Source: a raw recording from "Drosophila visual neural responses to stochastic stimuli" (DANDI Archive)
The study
The authors manipulate single cell types in the motion-detection circuit of the fly optic lobe, mostly through ion channel expression, and ask how the timing of excitatory and inhibitory inputs relates to the speed tuning of the direction-selective cells T4 (light edges) and T5 (dark edges).

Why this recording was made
It is one of many across genotypes. This living female has Mi4, an inhibitory input to T4, blocked with tetanus toxin. T4 and T5 express GCaMP6f (brighter when calcium rises). Left: fluorescence, fixed contrast. Right: dF/F against each pixel's 25th percentile in this clip, -100% black to +599.5% white. The clip covers 0 to 59.69 s, the start of a longer file; each of 195 frames averages 4 raw frames (about 0.31 s, taking 13 Hz as correct; the file header also says 3 Hz). Visual stimuli were used in the session, but what was shown during the clip is not stored. Scale and orientation are unknown. Frames were already motion-corrected; 331 of 780 raw frames with large shifts were moved back, leaving black margins, and pixels in these can give false dF/F. Stripes or uniform flicker are probably stray stimulus light. No structures are labelled.

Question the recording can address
Does T4/T5 fluorescence change during the session in a fly with Mi4 output blocked, where and when, and which changes are imaging artefacts?

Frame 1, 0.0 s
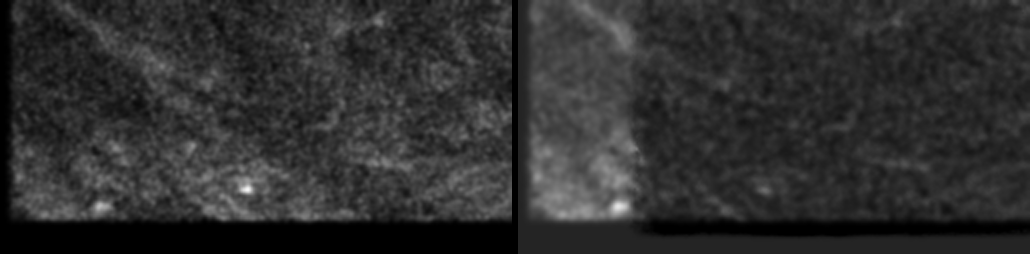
T4 and T5 are the fly's first direction-selective neurons on the pathways for light and dark edges. From other work, T4 dendrites lie in the innermost medulla layer and T5 dendrites in the first lobula layer, and both send axons to four lobula plate layers, one per preferred direction. T4 compares fast excitation from Mi1 and Tm3 with offset inputs, including GABAergic inhibition from Mi4 on one side of its dendrite. Here tetanus toxin cleaves synaptobrevin in Mi4 and stops its vesicle release, so T4 should lose part of its delayed inhibition, while T5, which draws mainly on Tm cells and CT1, should be less directly affected. GCaMP6f reports the resulting calcium but does not separate the two types.

At the start, the labelled neurites show weak, mottled fluorescence, with a faint oblique strand, probably a neurite bundle or neuropil edge, and two compact bright spots that could be boutons or bright processes. Across most of the tissue dF/F is low and fairly even, so no widespread calcium rise is evident, though one frame cannot establish rest. The high dF/F strip along one side ends at a straight boundary that cuts across structures, so it is most likely a baseline error from registration margins, not activity.

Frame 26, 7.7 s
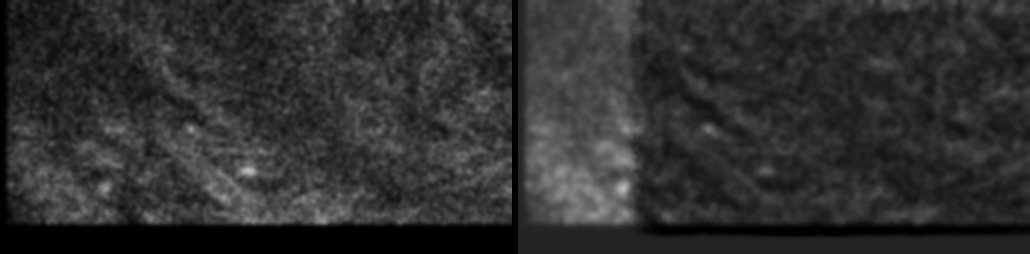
The brain most likely moved through the focal plane during this interval, with no clear sign that the T4/T5 population became active. The lower neurite bundle was somewhat brighter at 0.3 to 0.6 s than at the start, from a small calcium rise or sharper focus. By 2.5 s a small cluster of very bright spots appeared, and by 2.8 s it had grown and been joined by another bright spot farther off, with fainter ones along the strand. They dimmed together at 4.0 s, partly returned at 4.6 s and had gone by 5.2 s. A one- to few-second calcium burst in a few boutons would fit GCaMP6f kinetics. However, from 2.8 to 3.7 s the oblique strand also faded and the original compact spot vanished, and both were back afterward, which points to brightly labelled processes or boutons from another depth passing through focus. Muscle contraction or proboscis movement could push the brain this way, though neither is visible here.

At 7.7 s the strand is sharp again but shows paired light and dark edges in dF/F, as expected from resting neurites slightly displaced. The rest of the neuropil stays low, so blocking Mi4 produces no obvious sustained calcium rise here. The persistent strip at one side supports the baseline-error reading.

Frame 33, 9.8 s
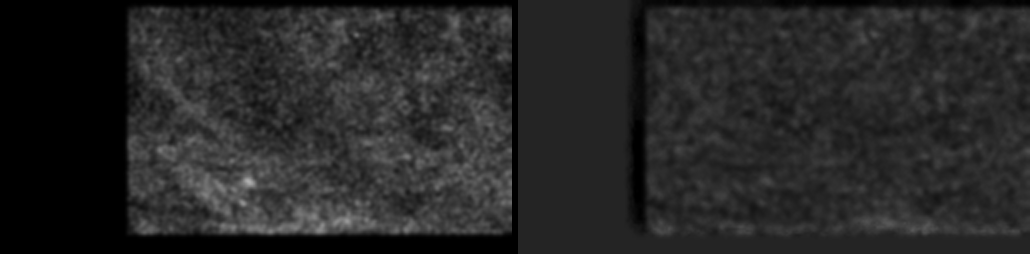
The brain or its imaging field shifted sideways, while T4 and T5 calcium showed no clear change. Between 9.2 and 9.8 s the tissue along one side left the scanned field, yet after realignment the oblique strand and its compact spot lie almost where they did before. The half-dim strip at 9.5 s places the jump within one averaged frame. Fly movement could cause this, but a shift of the preparation or field is also possible.

The strip's high dF/F vanished along with its tissue. Its baseline was therefore probably set by frames in which that region was blank, so the bright patches there were resting fluorescence from labelled neurites.

Around 8.3 to 8.6 s the compact spot faded while another appeared along the strand, and by 9.2 s the original was back. Such a brief exchange suggests small focus changes, although local calcium changes cannot be excluded. The remaining neuropil stays low and even, still with no sustained rise despite blocked Mi4 output.

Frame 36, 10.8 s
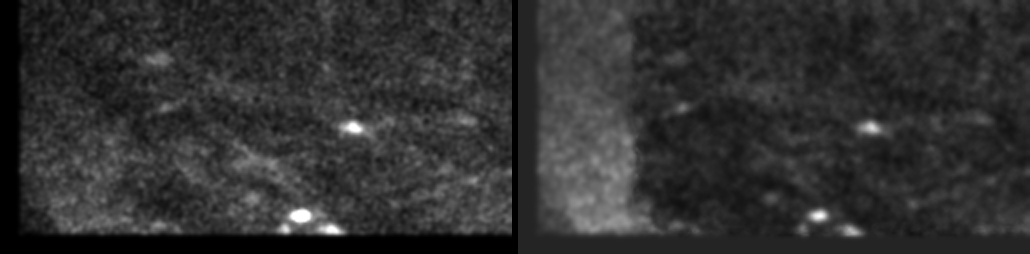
The brain most likely moved to a different depth again, so other T4/T5 processes came into focus. At 10.2 s the sideways jump had reversed, and the oblique strand and its compact spot were still there. By 10.5 s both had been lost, replaced by a tight group of three very bright spots, another farther off and a fainter patch. At 10.8 s these remain, with thin neurites not seen before.

A calcium burst could brighten boutons this fast, but it would not erase resting structures. The arrangement resembles the one at 3.7 s, when the strand also faded, which strengthens the focus reading. The spots' high dF/F would then compare bright processes with a baseline from dimmer tissue. The isolated spot brightens further by 10.8 s, from continued drift or perhaps calcium within it.

The high dF/F strip returned with its tissue at 10.2 s, before the spots, confirming its baseline origin. Population-wide activation is still not evident.

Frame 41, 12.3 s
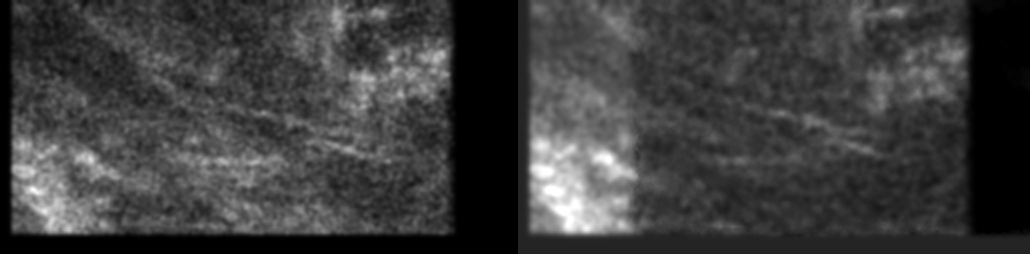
The brain slid back to its usual depth, and then a local calcium response probably spread through the T4/T5 arbor. The bright group and isolated spot persist through 11.1 s. At 11.4 s the isolated spot dims as the oblique strand starts to reappear, and by 11.7 s all the spots are gone. This exchange favours drift over calcium for the isolated spot's earlier brightening.

The strand does not simply return, however. At 11.7 s it is about 1.7 times brighter than when last in focus, with a branched end. By 12.0 s it is dimming while fine neurites brighten farther on, and by 12.3 s long, fine neurites run between two mottled bright patches, perhaps clustered terminals or dendrites. The resting pattern around them is mostly recovered, unlike during the earlier spot episodes, so changed depth explains this sequence less well than calcium moving from one group of neurites to the next. Motion crossing the visual field would do this, because T4 and T5 map visual space, but the stimulus is not recorded.

A sideways jump at 12.0 s blanks the opposite side and some blur remains. The patch in the low-baseline strip has inflated dF/F, yet its raw fluorescence also nearly doubles.

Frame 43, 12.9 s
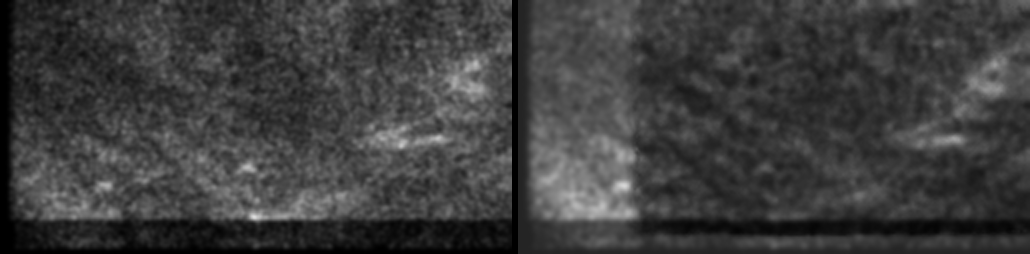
The T4/T5 calcium response most likely continued and moved to other neurites, while displacement blurred parts of the view. At 12.6 s the long, fine neurites have almost vanished and the mottled patch in the low-baseline strip has dimmed, and by 12.9 s that patch is reduced to a diffuse glow with a small spot. Fluorescence lingering for about a second in terminals or dendrites fits GCaMP6f clearing its calcium, although motion blur must account for some of the lost detail.

By 12.9 s the blank side has refilled, and a short bright process and a small patch lie near it. The process occupies a region already scanned at 12.3 s, so recovered field alone cannot explain it. The familiar compact spot is also visible again, so the usual depth is at least partly restored and local calcium is the likelier cause. Activity has thus shifted from one side of the arbor toward the other. The dark dF/F band along one edge reflects partly blank margins rather than inhibition.

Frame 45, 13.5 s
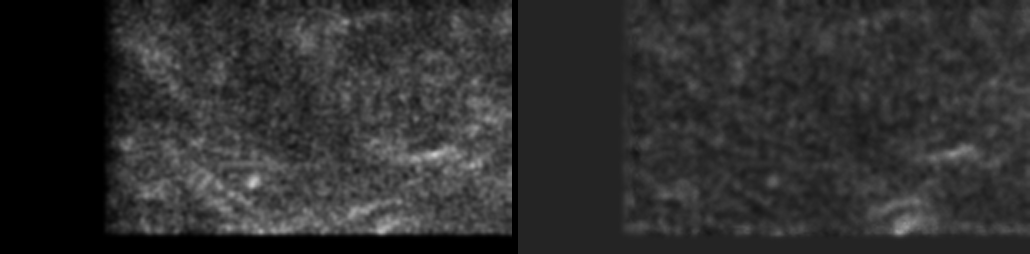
One short T4/T5 process most likely carried a brief calcium transient while the tissue or scan field jumped sideways again. It brightened sharply at 13.2 s and dimmed by 13.5 s, fast enough for GCaMP6f. Unlike the earlier spot groups, it brightened while the compact spot and the oblique neurites remained visible, so the usual plane was not lost. The small patch beside it faded over the same interval, as expected if activity was leaving it, though a slight tilt of the plane could contribute.

By 13.5 s, curved processes with a bright end appear at the tissue edge, where the dim, diffuse band lay before. With the plane held, they are probably the next neurites to become active, continuing the movement of the response through the arbor.

The high-dF/F strip disappears as its tissue leaves the field, again marking a baseline error. The remaining neuropil stays low, so the response is local and the Mi4 block has not produced a population-wide rise.

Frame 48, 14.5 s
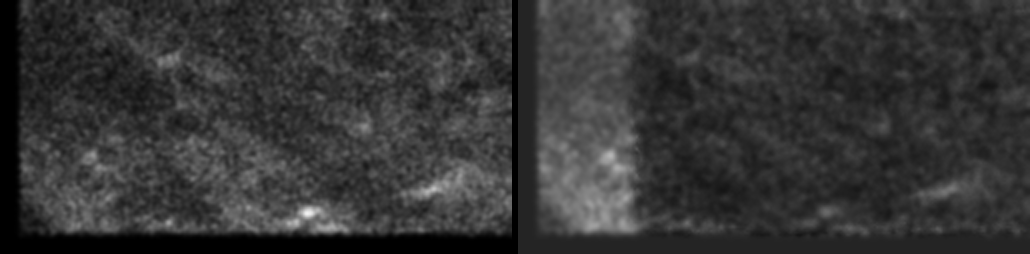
The local T4/T5 response most likely reached its last neurites and decayed, after which a small focus change followed. At 13.8 s a forked process, longer and brighter than the short one at 13.5 s, lay between it and the tissue edge. It stayed bright at 14.2 s and dimmed by 14.5 s, a time course GCaMP6f could follow. The oblique strand stayed recognisable throughout, so loss of the plane cannot account for the process. Its successive shapes suggest several neighbouring neurites active in turn rather than one.

The sideways jump reversed within the averaged frame at 14.2 s. By 14.5 s the returning tissue again had high dF/F from its low baseline. A bright spot then appeared near the tissue edge while the compact spot faded and another spot brightened on the strand. The same spots appeared together during the earlier loss of focus, so this last change is probably depth and not calcium. Elsewhere dF/F stays low: the response was confined to parts of the arbor.

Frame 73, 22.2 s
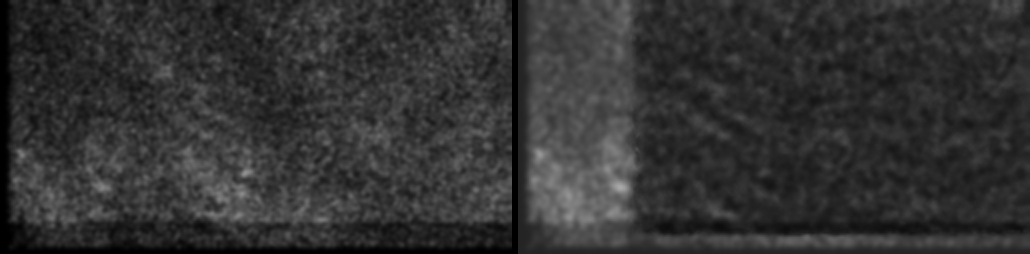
The T4/T5 arbor spent most of this interval near one depth, with no clear population calcium response. By 15.7 s the bright spot and short process near the tissue edge had gone, while oblique, roughly parallel neurites emerged and remained recognisable through 20.9 s. Their paired light and dark dF/F edges again fit small displacements of resting labelled structures. By 22.2 s the neurites are fainter, probably from slight focus loss or motion blur.

Inside the low-baseline strip, a compact spot, perhaps a bouton, is bright at 15.7 s, weaker or indistinct afterward, and bright again in nearly the same place at 22.2 s. Calcium could fluctuate there, but changing focus and an inflated dF/F scale make that unproven.

At 19.7 s the strip dims as a whole, consistent with a sideways jump within one averaged frame, not silencing. The bright line and adjoining dark band along the tissue edge at 22.2 s likewise reflect partly blank margins. Blocking Mi4 still produces no evident sustained rise here.

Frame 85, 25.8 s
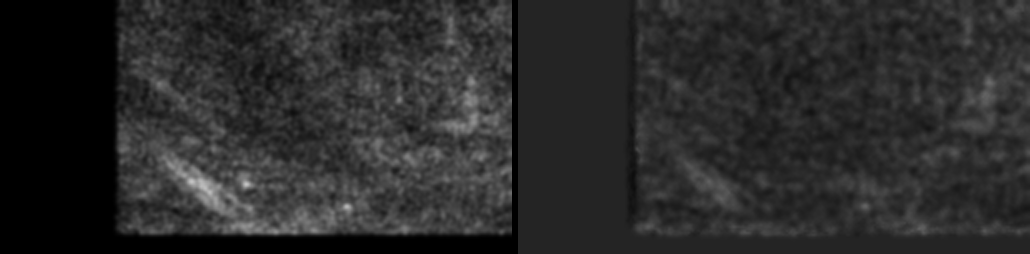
A second local T4/T5 calcium response most likely swept through the arbor within about two seconds. A faint oblique bundle at 22.8 s became a very bright, thick process by 23.4 s, about 1.8 times its earlier raw fluorescence, and its neighbouring strand joined it at 23.7 s. By 24.0 s the bundle was dim and the neighbour was sharp, with a fine side branch. At 24.3 s a small ring of bright profiles, perhaps terminals or dendrites, lit up beyond it with a thin neurite, at 24.6 s an arc still farther along, and at 25.2 s two intense spots lay near the opposite side. Only faint patches remained there by 25.8 s.

Throughout this, both resting strands and the compact spot beside them stayed visible, so the bright sites changed without the plane being lost. Groups of neurites activated in order are what motion crossing the visual field would produce in a retinotopic array. In other flies of this study, including a control held in a steady plane, local bursts also occur close to this time, which suggests a shared stimulus. The large sideways jumps here are movement, perhaps the fly's own. The bundle is moderately bright again at 25.8 s, while most neuropil stays low.

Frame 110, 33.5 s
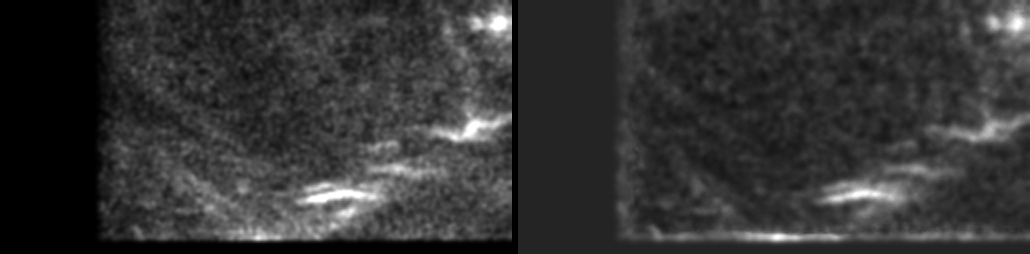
After several quiet seconds, T4 and T5 neurites on the side away from the oblique bands most likely responded strongly. Faint at first at 32.9 s and very bright by 33.2 to 33.5 s, a chain of elongated processes appeared across tissue that had been dim, joined at 33.5 s by a compact bright spot, perhaps a bouton. GCaMP6f can rise this fast. The faint oblique bands persist as the chain brightens, fading only slightly, so the plane was largely held and a calcium response is likelier than a newly focused depth. Fine, sharp processes where little was visible before fit sparsely active neurites standing out against weak resting label. Compared with the previous response, which began in the oblique bundle, this one starts on the opposite side, as it might if the stimulus entered another part of the visual field.

From 27.1 to 32.3 s the bundle was dimmer and more diffuse than at 25.8 s, sharpening slightly at the end, with little change in dF/F. The side strip came and went with the sideways jumps, and the bright dF/F line along the lower tissue edge, present by 32.3 s, probably has the same margin-baseline origin. Most neuropil remains low, so Mi4 block still produces no evident widespread activation.

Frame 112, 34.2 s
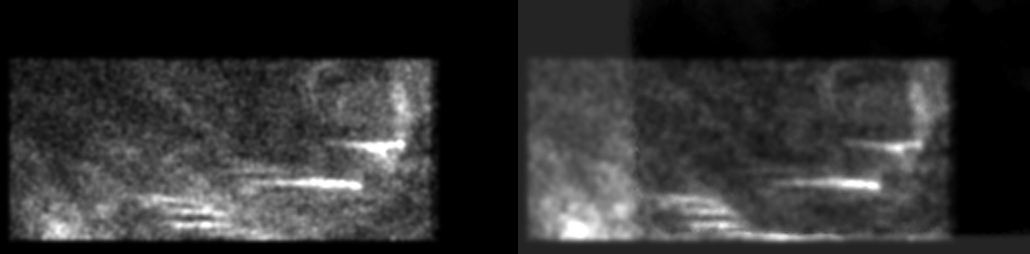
The T4/T5 response most likely spread along the arbor while the brain or scan field made a large, fast jump. By 33.8 s the angled process dimmed while a forked one appeared beside it, and a stack of short streaks lit up over the former oblique bundle. By 34.2 s the field had jumped sideways and vertically, yet after realignment that stack held nearly its place in the tissue and the resting strand kept its oblique course. Scanning distortion would have bent both, so these parallel processes are probably real neurites, perhaps axons, that became active, with some blur from movement. A ghost of displaced tissue at 33.8 s shows that at least that frame mixes positions.

Activity has thus travelled from the side where it began toward the bundle that responded about ten seconds earlier. The compact bright spot, perhaps a bouton, brightened further at 33.8 s but then left the imaged area, so its decay cannot be judged. The black dF/F regions are unscanned, not inhibited. The mottled patch in the side strip has an inflated dF/F, though its raw fluorescence is also clearly raised. Much of the neuropil between the active processes still shows little change.

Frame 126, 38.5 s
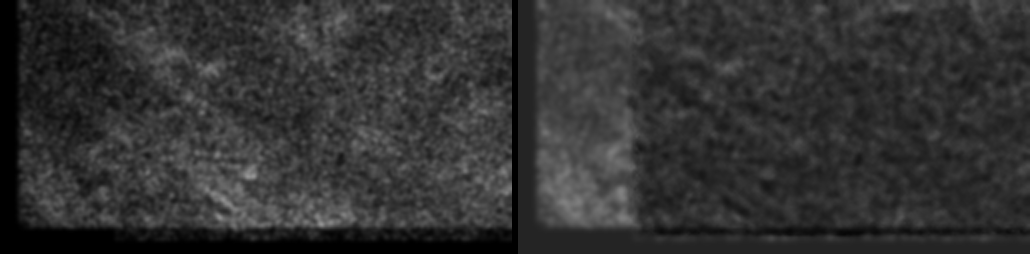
The T4/T5 response most likely reached the far end of the arbor, then decayed within about a second as the brain returned to its usual position. The mottled cluster in the side strip peaked at 34.5 s at about twice its resting raw fluorescence, so its change is more than the baseline error, although dF/F exaggerates it. At 34.8 s it was still bright, while sloping neurites and a kinked process joined a second mottled patch, perhaps terminals or dendrites. By 35.4 to 35.7 s nearly all of this had gone, and a half-dim side margin shows the field returning within those averaged frames.

The oblique strand could still be traced at 34.5 s and stayed recognisable from 36.0 through 38.5 s, so the new structures came and went against largely the same plane. Their successive fading fits GCaMP6f clearing calcium, with some motion blur. A compact spot beside the strand at 37.8 and 38.5 s, perhaps a bouton, shows little dF/F, which suggests resting label. The lower edge line turned from bright to dark as the margin shifted, not through inhibition. The remaining neuropil is low and even, with no sustained after-response despite blocked Mi4 output.

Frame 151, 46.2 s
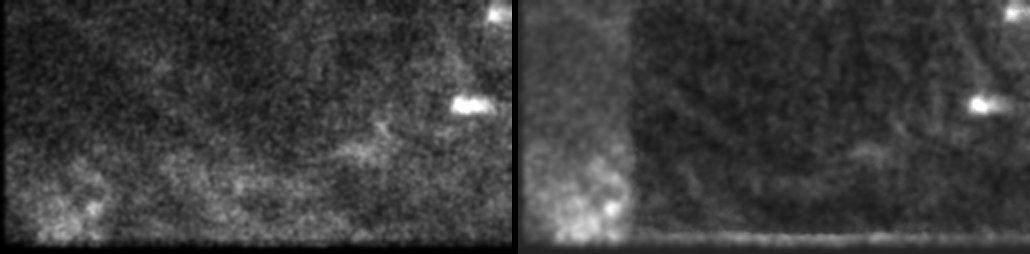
T4 and T5 neurites stayed quiet near one depth for most of this interval, then a new local calcium response most likely began. Through 44.9 s the oblique bands and their compact spot remained recognisable with little dF/F, despite sideways jumps. At 44.9 s a faint curved band emerged on the opposite side. By 45.8 s two bright spots, perhaps boutons or thick processes, appeared beyond a mottled patch, and by 46.2 s they were intense, with a fine neurite descending toward one of them. GCaMP6f could rise this fast. The compact spot faded at the same time, so a small focus change probably contributed, but the fine pattern of the rest of the field stayed close to its usual form, which favours calcium for the main change. As in the response near 33 s, activity started on the side away from the bundle.

Within the low-baseline strip, the mottled cluster also brightened by roughly half in raw fluorescence. The baseline error exaggerates this change but does not create all of it, so those neurites probably responded too. The remaining neuropil stays low, still without population-wide activation despite blocked Mi4 output.

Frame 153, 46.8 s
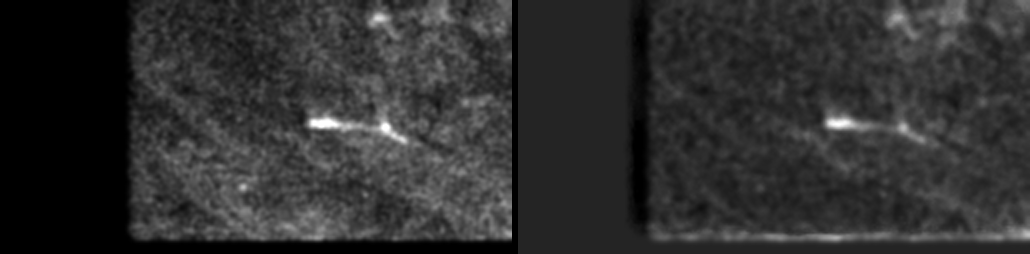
The T4/T5 calcium response most likely moved on through neighbouring neurites, toward the oblique bundle. At 46.5 s a curved process and a separate short one appeared near the former mottled patch, while the nearer intense spot narrowed to a small end with a kinked tail. By 46.8 s that end had almost gone, and the curved process had shrunk to a compact spot with a short tail, now joined by a thin link to the brightened short process. The two are therefore probably parts of one neurite, with the swellings perhaps boutons.

Opposite brightness changes along such a link could come from a neurite crossing a moving plane. But the oblique bands and the resting compact spot are visible again at 46.8 s, and the short process holds its place through the sideways jump, so a rise of calcium that reaches different parts in turn fits better. The mottled cluster left the scanned field, so its loss is not calcium decay. The remaining neuropil stays low.

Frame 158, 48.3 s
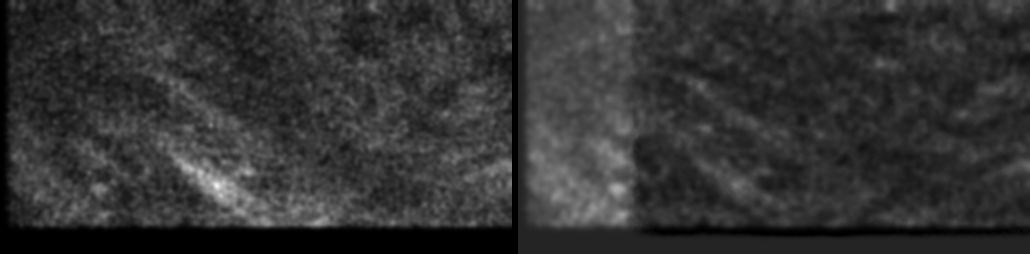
The T4/T5 response most likely completed its passage by reaching the same oblique bundle that responded near 23.4 s, then began to decay. By 47.1 s the linked process had faded while a separate oblique strand appeared beside it, and by 47.4 s both were nearly gone and a bright, thick process lay near the lower tissue edge. At 47.7 s this resolved into about three parallel strands, and at 48.0 s into two sharp ones, so the bundle contains several neurites, possibly axons, some active earlier than others. Its raw fluorescence rose about 1.9-fold.

The compact resting spot and the fainter strand stayed in view, which argues against a change of depth as the main cause. Near 23 s the bundle led and the opposite side followed; here the order is reversed, as a stimulus moving the other way across a retinotopic array could cause. That remains a guess without the stimulus record. By 48.3 s the bundle is dimmer with only modest dF/F, as expected during calcium clearance, though slight blur contributes. The side strip's high dF/F returned with its tissue after the sideways jump. The remaining neuropil stays low, without population-wide activation despite blocked Mi4 output.

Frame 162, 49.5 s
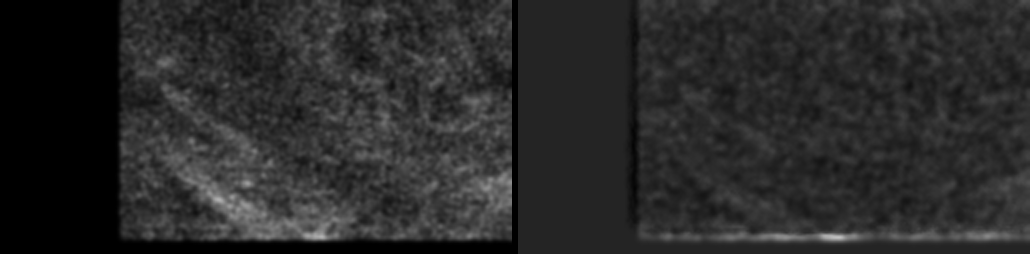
The T4/T5 bundle returned to about resting fluorescence, most likely as calcium was cleared. Its raw signal fell smoothly from 48.3 s and reached its usual level by about 49.5 s, with a time constant near 0.6 s measured from its peak, plausible for GCaMP6f after brief activity. The bundle narrowed to a sharp strand by 48.9 s and broadened through 49.5 s, so small focus shifts are superimposed, but the fainter oblique strand beside it stayed recognisable throughout and the plane was held. By 49.5 s both are still visible in raw fluorescence but barely stand out in dF/F, so what remains is mostly resting GCaMP6f label.

In the low-baseline strip, a compact spot, perhaps a bouton, held its place and weakened by 49.2 s, before its tissue left the scanned field at 49.5 s; its later calcium is therefore unknown. The lower edge turned from dark to bright in dF/F as the margin moved, and its brightest point is probably a resting neurite measured against partly blank frames. The remaining neuropil is quiet, with no sustained after-response despite blocked Mi4 output.

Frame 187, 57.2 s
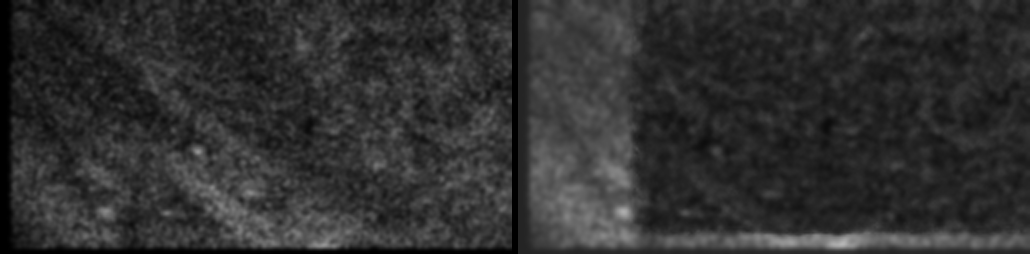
The T4/T5 arbor stayed close to its usual depth with small focus shifts, and shows no clear calcium response. The neurite bundle softened by 52.0 s, was most diffuse at 56.0 s and was sharper again by 57.2 s beside the fainter oblique strand. Both barely stand out in dF/F, as expected from resting GCaMP6f label coming in and out of focus.

The main exception is a tight cluster of bright spots, perhaps boutons, near the lower tissue edge from 52.6 to 53.8 s, gone by 54.2 s. GCaMP6f could rise and decay in that time, but the cluster lies where the bright group appeared during the early losses of focus, and as then a spot on the oblique strand brightens with it while the bundle loses definition. A partial shift toward that same depth is therefore likelier than activity. Its strongest dF/F lies in the edge line, where the baseline is unreliable.

In the refilled side strip, a compact spot recurs in nearly the same place and is brightest at 57.2 s. It sharpens along with the strands, which favours a resting bouton over activity. Blocking Mi4 still produces no evident sustained rise.

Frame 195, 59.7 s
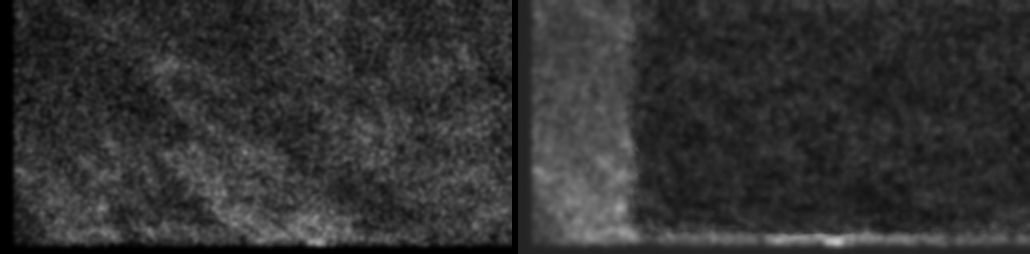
T4 and T5 neurites end the clip near their usual depth and close to resting fluorescence, with no clear calcium response. The bundle and fainter strand blurred at 57.5 s, regained fine texture during the sideways jump at 58.2 to 58.5 s, blurred again at 58.8 s and sharpened by 59.4 s, while barely standing out in dF/F. Calcium clearance would dim neurites without repeatedly blurring and resharpening them, so small focus shifts fit better.

The compact spot beside the strand faded with the first blur and did not clearly return, so the plane was probably not exactly restored, though a local calcium fall is possible. In the refilled side strip, a weaker spot returned near its former place, consistent with a resting bouton.

Across the clip, T4/T5 neurites most likely responded in brief, local bursts that moved through the arbor near 12 to 14, 23 to 25, 33 to 35 and 46 to 48 s, and returned to rest between them. Blocking Mi4 produced no evident sustained or population-wide rise. Without the stimulus record, these bursts cannot show whether direction or speed tuning changed.

